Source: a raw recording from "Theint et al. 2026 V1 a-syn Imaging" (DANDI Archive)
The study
Thy1-jRGECO1a mice were injected in primary visual cortex (V1) with alpha-synuclein pre-formed fibrils, which seed aggregates, or a control solution, then imaged awake through a cranial window over the following months, to model aspects of Lewy body dementia.

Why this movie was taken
It is one of many two-photon recordings, at several depths and times, of spontaneous activity or responses to drifting gratings. Here awake, head-fixed male mouse 123 faces a black screen 7 months after injection, with no grating shown; fibrils or control is not stated. The plane is in upper V1, 58 µm deep. jRGECO1a brightens in neurons and their processes when they fire; it does not report aggregates. Left: fluorescence, fixed contrast. Right: dF/F of the same field against each pixel's 30th percentile in this clip, 0% (black) to +60% (white), smoothed; faint flickering grain is photon noise. The clip is a 59.6 s excerpt (raw frames 2155-2754 of 3000, 10 Hz); each of its 150 frames averages 4 raw frames (0.4 s), so faster events are blurred. Rigidly aligned; motion in depth and bleaching uncorrected. Pixels 1.1 µm. It was not selected for content and may be uneventful.

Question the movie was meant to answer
What spontaneous activity, if any, occurs in this field, where and when, as part of asking whether alpha-synuclein pathology affects V1 activity?

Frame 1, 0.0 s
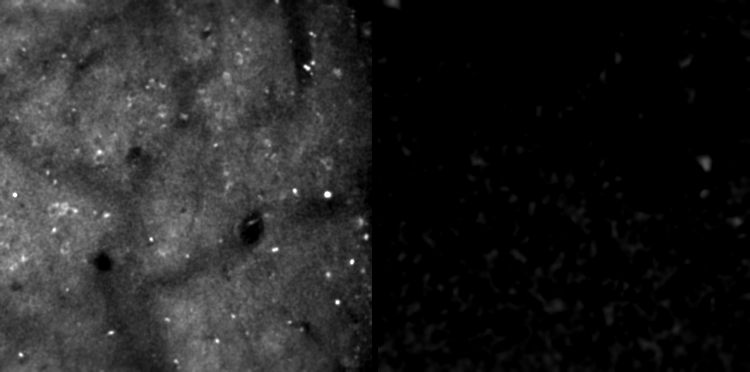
This is the superficial cortex of an awake mouse's V1. At 58 µm the plane should lie in layer 1, since the border with layer 2 in mouse V1 is typically near 120 µm (PMC7092962); here apical tufts of deeper pyramidal neurons meet long-range and local axons. Thy1 drives jRGECO1a mainly in excitatory neurons, so the diffuse glow is probably their densely packed, unresolved dendrites and axons, with a few small ring-like profiles that may be unusually shallow layer 2 cell bodies with dim nuclei. Blood vessels lack indicator: the rounded dark holes are probably vessels diving into cortex, and the broad dark bands vessels or shadows of pial vessels above. The compact, very bright spots may be indicator accumulated in lysosomes, as known in these mice (PMC6181368), or autofluorescent lipofuscin; their brightness alone shows neither firing nor alpha-synuclein.

When these neurons spike, calcium enters and jRGECO1a brightens. With no grating, activity would reflect internal drive, arousal and movement, and the recording asks whether such activity occurs here.

At this moment the network is quiet: almost all the neuropil sits near or below its own baseline in dF/F, with weak grain in the lower half resembling photon noise. One small, modestly raised patch near the right edge could be local activity, but one frame cannot separate it from noise.

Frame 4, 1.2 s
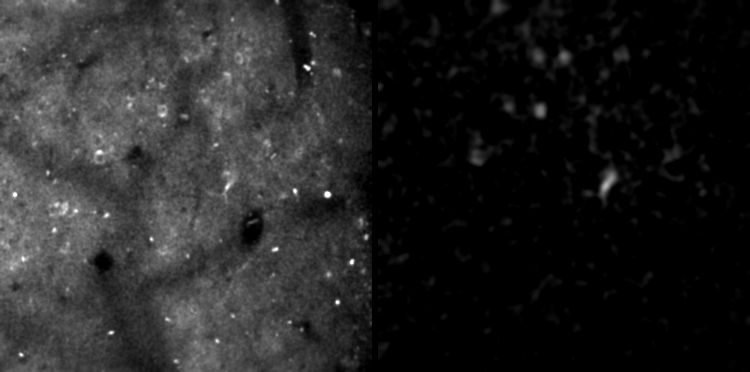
The network leaves its quiet state with a brief, field-wide event. By 0.4 s the neuropil has risen 11–17% in every part of the field, then weakens by 0.8 s and is back at baseline by 1.2 s. This fits many dendrites and axons firing together, perhaps with a shift in arousal or a movement, after which calcium is cleared. Neither of those is recorded here. The compact bright spots do not brighten with the neuropil, so the rise is a calcium signal rather than a change in illumination.

One short, curved process just above the large vessel lights up with this event and keeps brightening to 1.2 s, after the neuropil has fallen. It is probably a dendrite segment, held up by its own continued or stronger calcium entry.

Several soma-sized, ring-like profiles in the upper half also stand out at 1.2 s, supporting the idea that they are uppermost layer 2 cells. One high in the upper field was already rising at 0.4–0.8 s, so these cells probably spike on their own schedules. The earlier right-edge patch has not persisted, so it gives no evidence of sustained activity.

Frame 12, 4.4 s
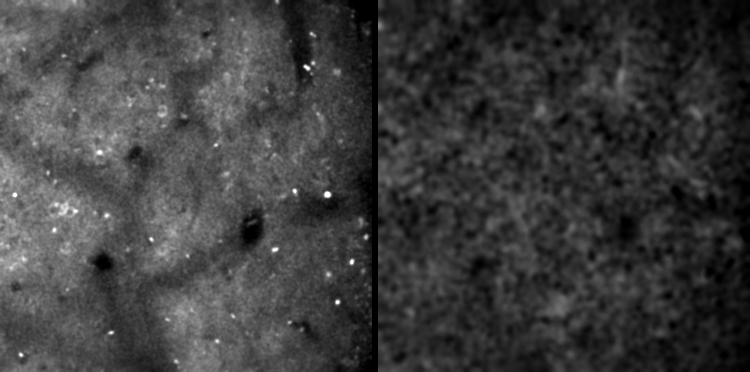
The superficial network stays mostly quiet, broken by brief firing in individual cells. The curved process fades by 1.6 s and is lost soon after, as expected when calcium is cleared from a dendrite after a short event. The small soma high in the upper field stays raised from 1.2 s, peaks at 2.4 s and is back at baseline by 3.2 s, probably a run of spikes. At 3.2 s a single soma-sized profile near the left-hand vessel lights up, then is near baseline by 4.0 s. Its surroundings stay dim, so a short burst of its own spikes is likely.

The neuropil rises weakly at 1.6–2.8 s, returns to baseline by 4.0 s, then rises 13–15% in all parts of the field at 4.4 s. The two vessel holes, which contain no indicator, barely change. Dendrites and axons are probably firing together, driven by input shared across the field, perhaps with arousal or movement. Soma rings look fainter only because the neuropil around them has brightened; the bright spots and vessel outlines stay in place.

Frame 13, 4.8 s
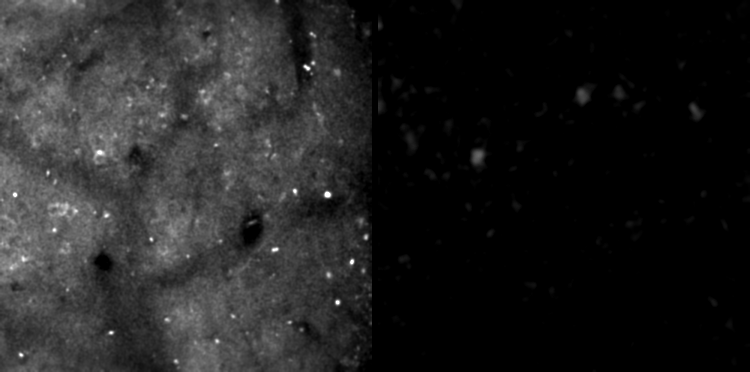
The field-wide calcium event ends abruptly: within 0.4 s the neuropil drops from raised everywhere to just below its baseline. In Thy1-jRGECO1a mice the indicator dims with a half-time of only about 110–180 ms (PMC6181368), so one 0.4 s step is long enough for most of the signal to clear once firing stops. The evenness of the fall suggests that an input shared across the field has ended. The compact bright spots and vessel outlines do not change between the two moments, so nothing indicates that the tissue left the plane.

A few soma-sized profiles remain modestly raised against the dark neuropil, most clearly one beside the bright spot left of centre and one in the central upper field, with weaker ones farther right. These are probably layer 2 cells that have just fired a few spikes, during or just after the shared event.

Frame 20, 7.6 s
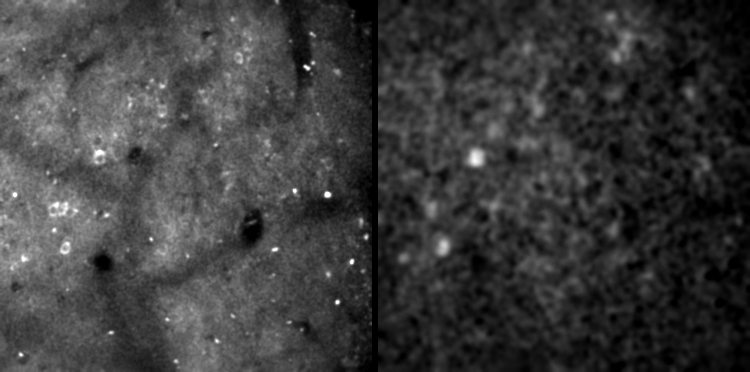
Individual layer 2 cells now fire at separate times, as expected of independent spiking. The soma beside the bright spot left of centre, already raised at 4.8 s, peaks at 5.2 s, dims by 5.6 s and is near baseline by 6.4 s, as expected when calcium enters during a short burst and is then cleared. The central upper soma is at baseline at 5.2 s but brightens at 5.6 s, together with a weaker profile to its left. The faint profiles farther right fade by 5.2 s, so their firing remains unproven.

After a lull, a soma near the left-hand vessel lights up at 7.2 s against dark neuropil and stays bright at 7.6 s, probably another burst of the cell that fired at 3.2 s. At 7.6 s the left-of-centre cell brightens again and a ring-shaped soma in the upper right begins to rise, this time within a field-wide neuropil rise of 10–16%. A shared input could have helped recruit them, although the left-hand cell was active before it arrived.

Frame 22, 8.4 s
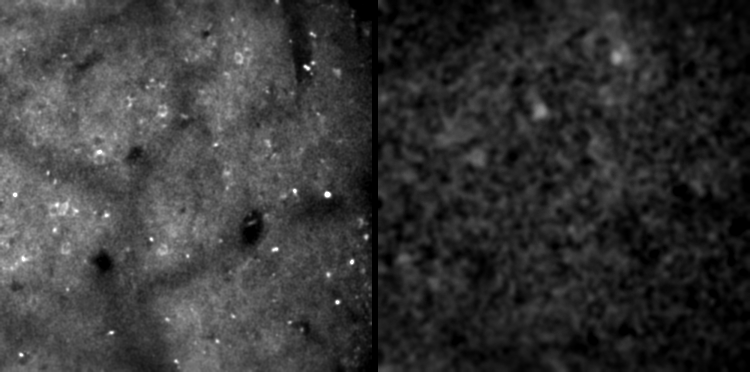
Individual layer 2 cells keep changing separately while the neuropil switches off and on. The 7.6 s neuropil rise has gone by 8.0 s, leaving the field slightly below baseline, and partly returns by 8.4 s. jRGECO1a is fast enough in these mice to follow this, so brief pulses of shared input are the likely cause. The bright spots and vessels stay unchanged.

Against the dark neuropil, the ring-shaped soma in the upper right peaks at 8.0 s and dims by half at 8.4 s, having begun to rise at 7.6 s. That rise and fall over more than a second, out of step with the neuropil, is good evidence of a short burst. The upper end of the curved process above the large vessel also lights at 8.0 s, probably a dendritic signal. The soma near the left-hand vessel dims by 8.0 s, consistent with calcium clearance after its own firing, and an upper-field soma brightens modestly at 8.4 s, perhaps with a few spikes.

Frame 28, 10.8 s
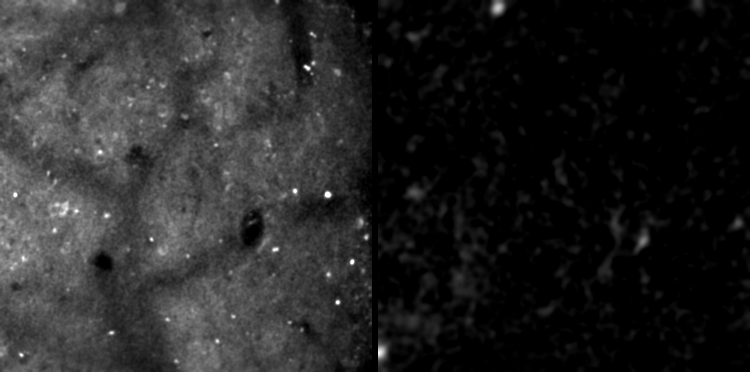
Layer 2 cells fire one after another, and then a strong field-wide event takes over. The upper-field soma stays modestly raised through 9.2 s, while the soma beside the left-of-centre bright spot climbs at 9.2–9.6 s, probably as calcium accumulates over successive spikes. A neighbour to its right brightens only at 9.6 s, and the curved process above the large vessel flashes at 8.8 s, perhaps a brief dendritic event. These differing time courses show separate activity.

At 10.0 s the neuropil rises across the whole field, by 15–23% and most in the upper right, while the vessel holes lag. A far-left upper soma and a soma with a thin process in the upper right stand out above it, so some cells probably fire with this shared input. The neuropil stays high at 10.4 s and is back near baseline by 10.8 s, a fall slow enough for calcium clearance. A thin oblique process beside the large vessel then remains lit while the vessel's outline is unchanged, so it is probably a dendrite still holding calcium.

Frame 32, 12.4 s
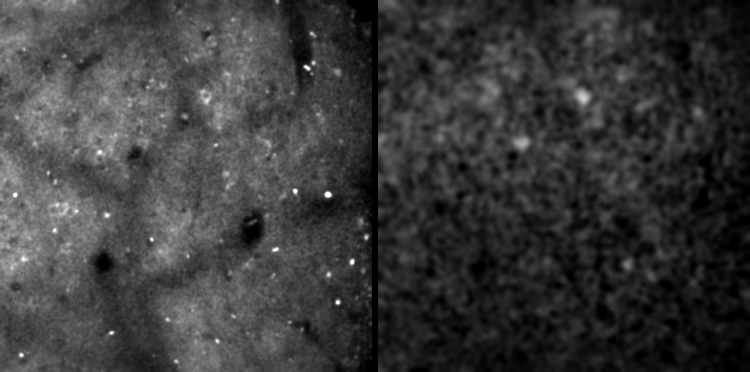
Several cells fire briefly between pulses of neuropil activity. The neuropil rises weakly at 11.2 s, mostly in the upper field, falls by 11.6 s, then rises 9–16% field-wide at 12.4 s, again strongest in the upper half. Two small upper-field profiles stay raised through the 11.6 s drop, which favours their own calcium.

At 12.0 s a soma just below the large vessel lights up strongly against dim neuropil and falls to about a third by 12.4 s, as a short burst and fast clearance would produce. In the same frame an elongated upper-field cell brightens, with a broken line of signal running down toward the curved process above the vessel. These two cells lie roughly 170 µm apart, so they probably share an input, or one distant drive, rather than each other's local neighbourhood.

At 12.4 s the central upper soma, last active at 5.6 s, is the best new candidate. The patch beside the small vessel is the same profile that lit at 9.6 s, so it is probably a cell firing again rather than a moving vessel edge.

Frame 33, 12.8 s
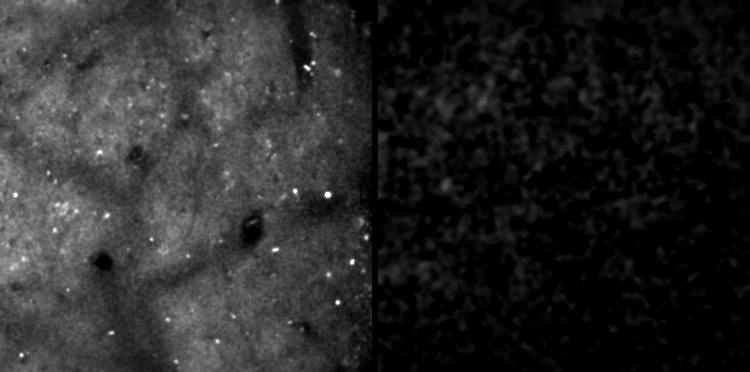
The shared activity subsides and no cell takes over. Within 0.4 s the neuropil falls from 9–16% above baseline to only 1–4%, which the fast jRGECO1a decay known in these mice allows once firing stops. The central upper soma drops with it, from about a third above its resting level to near it, as expected after a short burst.

Its ring looks lost because a resting cell is barely brighter than the surrounding neuropil; the overall pattern of upper-field rings, bright spots and vessel outlines is the same as before, so the tissue has not visibly changed plane. The patch beside the small vessel fades too, like any briefly active cell. The faint patches that remain barely exceed the noise, so no cell is convincingly active now.

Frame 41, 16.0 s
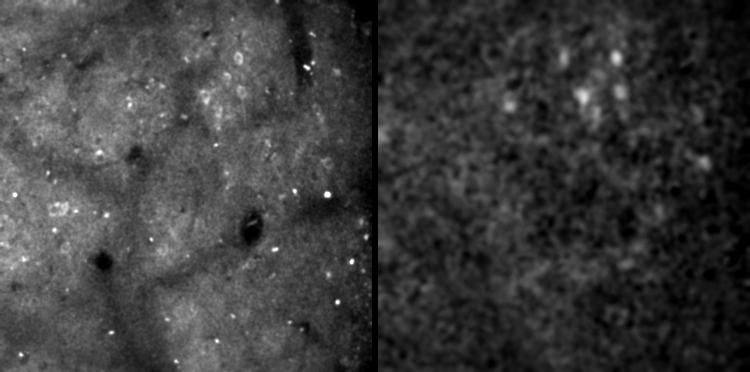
Three upper-field and mid-field neurons give some of the strongest evidence of spiking so far, firing while the surrounding neuropil is silent. At 13.6 s a small soma high in the upper field and a far-right soma brighten within a modest neuropil rise. The neuropil then falls below baseline everywhere by 14.0 s and stays low for more than a second, probably a pause in shared input.

Against this background the elongated upper-field cell and the soma below the large vessel, which also fired together at 12.0 s, rise step by step from 14.4 s to a joint peak at 15.6 s, and a ring-shaped soma above the elongated cell joins them at 15.2 s. A build-up over 1.2 s is what calcium summing over repeated spikes would give, and the repeat pairing hints at a common drive.

By 16.0 s the pair has lost about three quarters of its signal and the ring more than half, within reach of jRGECO1a's fast decay. The neuropil rebounds at the same moment and a different upper-field cluster brightens, so activity has passed to other cells.

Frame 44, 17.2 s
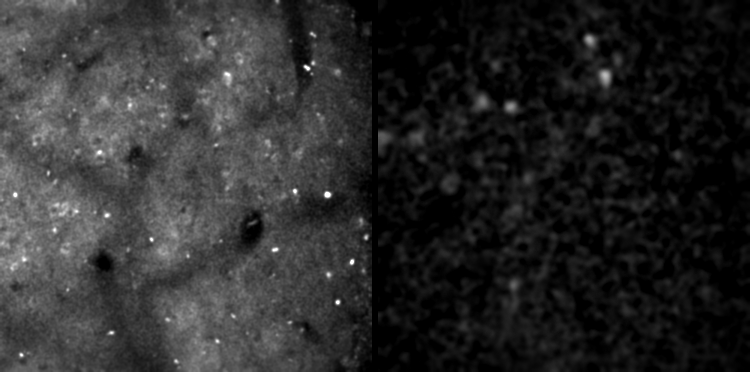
Several upper-field neurons fire within a brief calcium event. At 16.4 s the neuropil falls below baseline everywhere and the 16.0 s cluster is only faintly raised. Fast clearance allows this, and those cells probably fired only briefly with the shared input.

At 16.8 s a teardrop-shaped soma brightens strongly, with a thin process running from it toward the field's centre, probably a dendrite filling with calcium during a burst. Neuropil rises across the field at the same time, most around this cell in the upper right, so local shared input is likely. A soma beside a small upper vessel and one farther left, near a row of bright spots, brighten together with it.

By 17.2 s the dendrite has gone and the neuropil is near baseline, but all three somata are still raised at roughly half to two thirds of their peak. Somata outlasting the neuropil is what stronger calcium entry into those cells would give. The vessel beside the one soma is unchanged, so its signal is not an edge effect.

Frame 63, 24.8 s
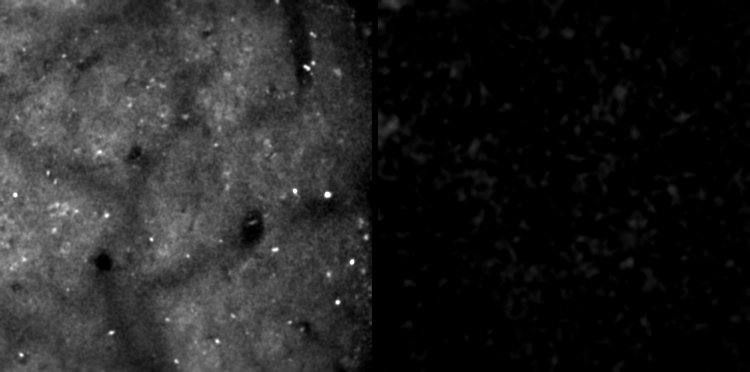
Layer 2 cells fire in turn, and a soma and a dendrite light up together near the end. The teardrop-shaped soma and its partners are back near baseline by 18.4 s. The ring-shaped upper-right soma fires at 18.8–19.2 s, then the upper-field soma some 75 µm to the left of the teardrop cell peaks at 19.2–19.6 s and declines to 20.8 s, probably a prolonged burst. The soma near the left-hand vessel also peaks at 19.2 s and decays over the next 0.8 s, amid a moderate neuropil rise that lasts until 21.2 s; shared input could have driven them.

The neuropil is silent at 22.4 s. At 22.8 s the elongated upper-field cell brightens strongly, together with the curved process above the large vessel. This could be one neuron's soma and dendrite, or two cells driven together. Both are nearly gone by 23.2 s. The neuropil then recovers only partly, mostly toward the upper left at 23.6 s. By 24.8 s no neuron is convincingly active, while the resting ring pattern is still there.

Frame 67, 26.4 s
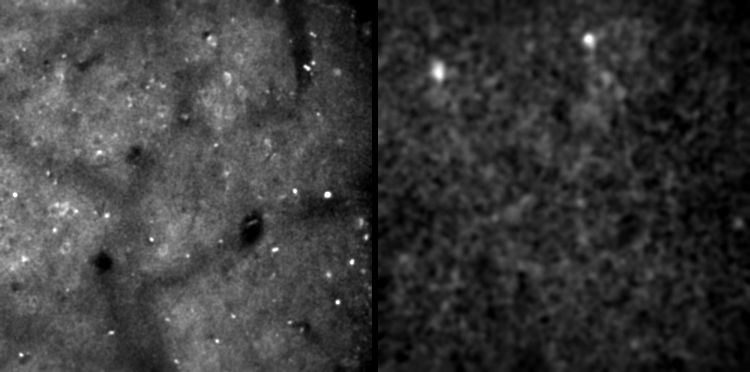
One layer 2 cell fires a short burst, and two others follow when the neuropil recovers. The soma near the left-hand vessel is faintly raised at 25.2 s, peaks at 25.6 s as a bright ring and is halfway down at 26.0 s, when the neuropil is below baseline everywhere. It is near baseline by 26.4 s. That rise and decay, out of step with the neuropil, is good evidence for calcium from its own spikes.

At 26.4 s the neuropil rises about 20% above its 26.0 s level across the whole field, probably as shared input resumes. Two upper-field somata light up far more than their surroundings: the far-left one also stood out in the 10.0 s event, and the one beside a small vessel fired at 16.8 s. They are therefore known cells active again, and bursts are likely in both. The vessel and the bright spots around them have not moved, so edge displacement is an unlikely explanation.

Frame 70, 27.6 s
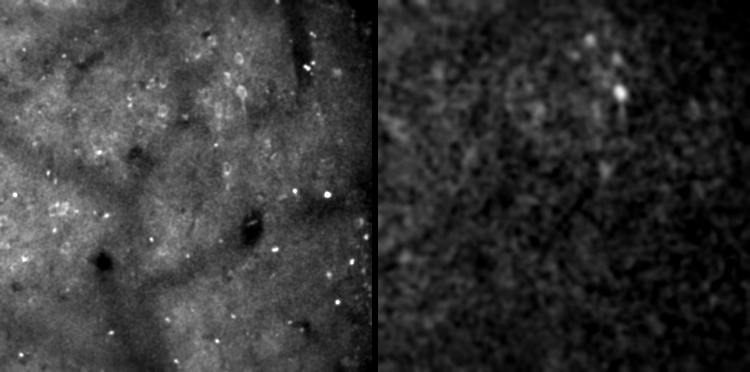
Several layer 2 cells in the upper field fire within about a second. At 26.8 s the neuropil drops below baseline everywhere, yet both profiles from 26.4 s stay faintly raised, which supports calcium of their own. The left one is nearly gone by 27.2 s, while the one beside the small vessel is clearly raised again at 27.2 s and dimmer at 27.6 s.

At 27.2 s the elongated cell brightens strongly, along with the teardrop-shaped soma of 16.8 s just above it; both were already slightly raised at 26.4–26.8 s, so bursts are likely. By 27.6 s both have faded sharply, as fast clearance allows, and a second, separate soma to their right lights up with a thin process, probably its dendrite.

The elongated cell also fired at 15.6 s, but its companions differ: then it was the ring-shaped upper-right soma and the soma below the large vessel, with the teardrop cell following later. The upper-field group is therefore repeatedly active, without repeating a fixed order.

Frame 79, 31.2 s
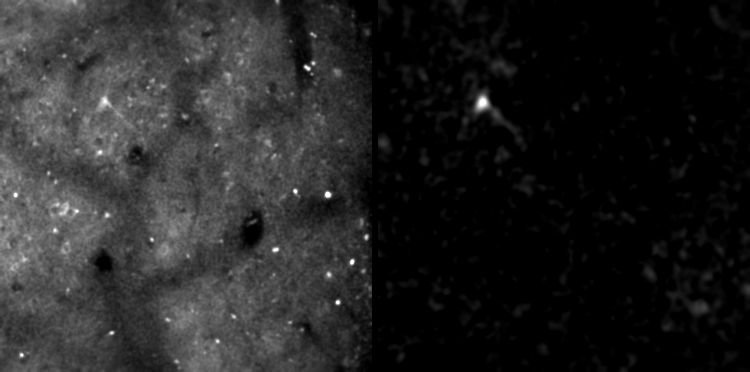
Several neurons fire in turn, ending with a striking burst in a cell and its dendrite. The soma with a thin process from 27.6 s is quiet at 28.0 s, then builds to a stronger peak at 29.2 s; a gap of this length fits two bursts separated by fast clearance. The far-left upper soma, seen at 26.4 s, fires again from 28.4 s, peaks at 28.8 s and is still raised at 29.6 s after the neuropil has dropped. The teardrop cell and the soma beside the left-of-centre bright spot join at 29.2 s.

The strongest burst is in the central upper soma, just left of the teardrop cell: raised at 30.0 s, it far outshines its neighbours at 30.4 s. Neuropil rises with it by 14–20%, most in the upper field, so shared input is likely.

At 30.8 s a triangular soma farther left lights up with a thin process running toward the field's centre, probably a dendrite, and the soma peaks at 31.2 s as the neuropil reaches baseline. The fixed bright spots and vessels are unchanged, so calcium from its own burst is the likeliest cause.

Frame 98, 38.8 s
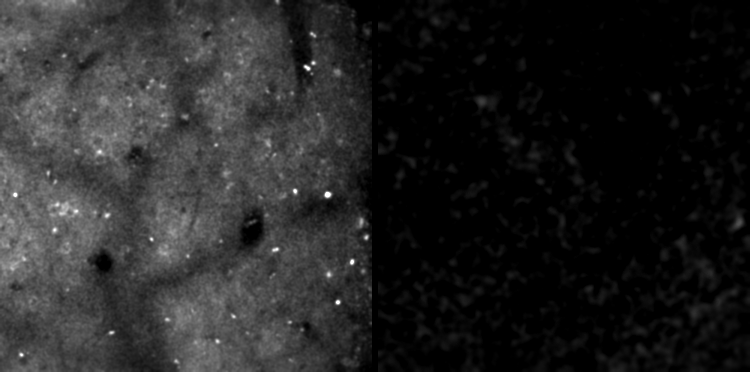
The neurons mostly fall quiet, with weak, scattered firing. The triangular soma falls to about half its peak by 31.6 s and its process has gone by 32.0 s; the soma then holds a low signal to 32.8 s, probably calcium clearance with a few further spikes. It flickers weakly again at 35.6 and 38.0 s.

The upper-field soma is raised from 32.0 to 33.6 s while the neuropil pattern changes around it, so a few spikes are likely. At 36.4 s it sits at the end of a short chain, either a dendrite or stacked somata. The lower-left soma gives the clearest burst: silent at 36.8 s, it brightens abruptly at 37.2 s together with a small soma high in the upper field, then falls by half at 37.6 s and is near baseline by 38.4 s, as expected of clearance.

The neuropil stays weak and uneven, with a modest rise at 33.2 s, giving no secure sign of strong coordinated firing. At 38.8 s the field is silent.

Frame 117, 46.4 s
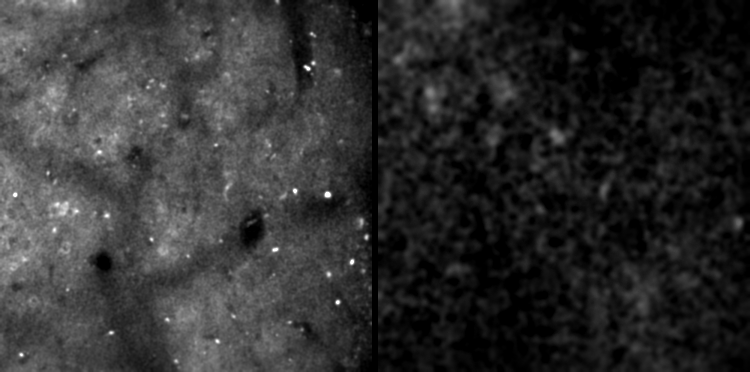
Individual layer 2 cells fire separately again, giving some of the clearest single-cell bursts so far. The upper-field soma, faintly raised at 40.0 s, peaks at 40.4 s, then declines steadily through 41.6 s to baseline by 42.4 s. That slow fall outlasts jRGECO1a's own decay, so it probably kept spiking at a falling rate. One cell of the group near the left-hand vessel brightens modestly at 42.4 s. At 42.8 s a small angular profile with fine branches lights up near the upper-right vessel, probably a soma or a dendritic branch point.

The lower-left soma gives the strongest case: it climbs from 44.0 s in steps to a peak at 45.2 s, where it far outshines the field while the neuropil stays near baseline. It loses more than two thirds of its signal by 45.6 s and is near rest by 46.4 s, as expected when spikes summate and calcium is then cleared quickly. A far-left soma also brightens at 44.8–45.2 s.

The curved process above the large vessel is weakly raised at 41.2 s, probably dendritic calcium. The uneven neuropil rises at 41.2 and 46.4 s could be local input.

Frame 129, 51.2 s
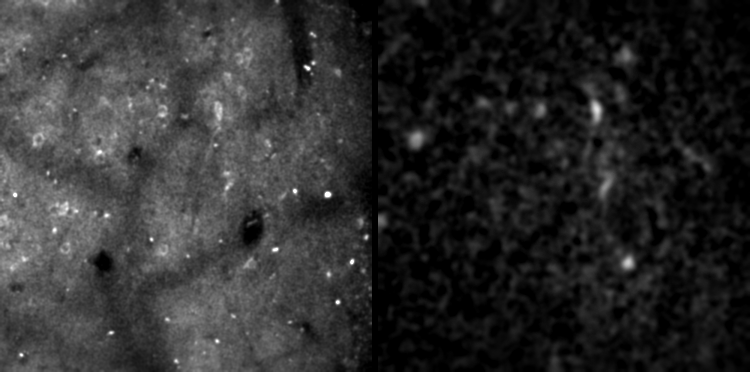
A dendritic event is the most likely local activity early in this interval. At 47.2 s the neuropil rises only modestly, but one small focus in the upper field far exceeds it, with a diffuse vertical streak running down toward the curved process above the large vessel. No soma appears there, so calcium probably entered several branches of an apical tuft, seen partly above or below the plane. A remnant persists at 47.6 s and by 48.0 s only a faint trace remains near that process, consistent with clearance.

The neuropil then sinks gradually to about baseline and drops well below it at 50.4–50.8 s. This could reflect waning input followed by a pause, and no cell fires convincingly.

By 51.2 s the neuropil recovers as several cells fire together: the elongated upper-field cell with its bright crescent, the soma below the large vessel, a far-left soma and, more weakly, the curved process and the upper-field soma. The elongated cell and the soma below the vessel also lit together at 12.0 and 14.4–15.6 s, so the pair probably shares a drive.

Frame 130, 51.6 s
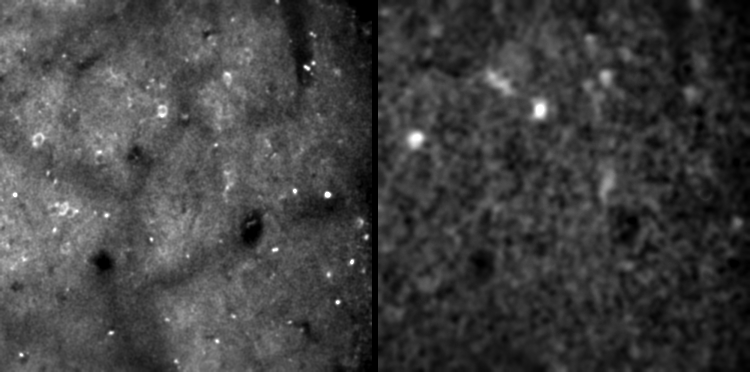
Two layer 2 cells fire together here within a field-wide event. The far-left soma and the ring-shaped upper-field soma, both already raised at 51.2 s, brighten strongly within 0.4 s. Their gain of about 50% over the local neuropil far exceeds the neuropil's own rise of 14–17%, so bursts are likely, probably recruited by the same shared input.

Meanwhile the elongated cell's crescent and the soma below the large vessel fall to a quarter or a third of their 51.2 s signal. With a half-decay of 110–180 ms in these mice, that is what a short burst that has just ended would leave, while the teardrop cell above begins to brighten.

A short diagonal segment beside the upper-field soma also lights up without an obvious soma of its own, perhaps a dendrite. The curved process above the vessel stays raised. The vessel holes lag the neuropil because they contain no indicator, and the bright spots stay steady, so the rise reflects calcium in dendrites and axons.

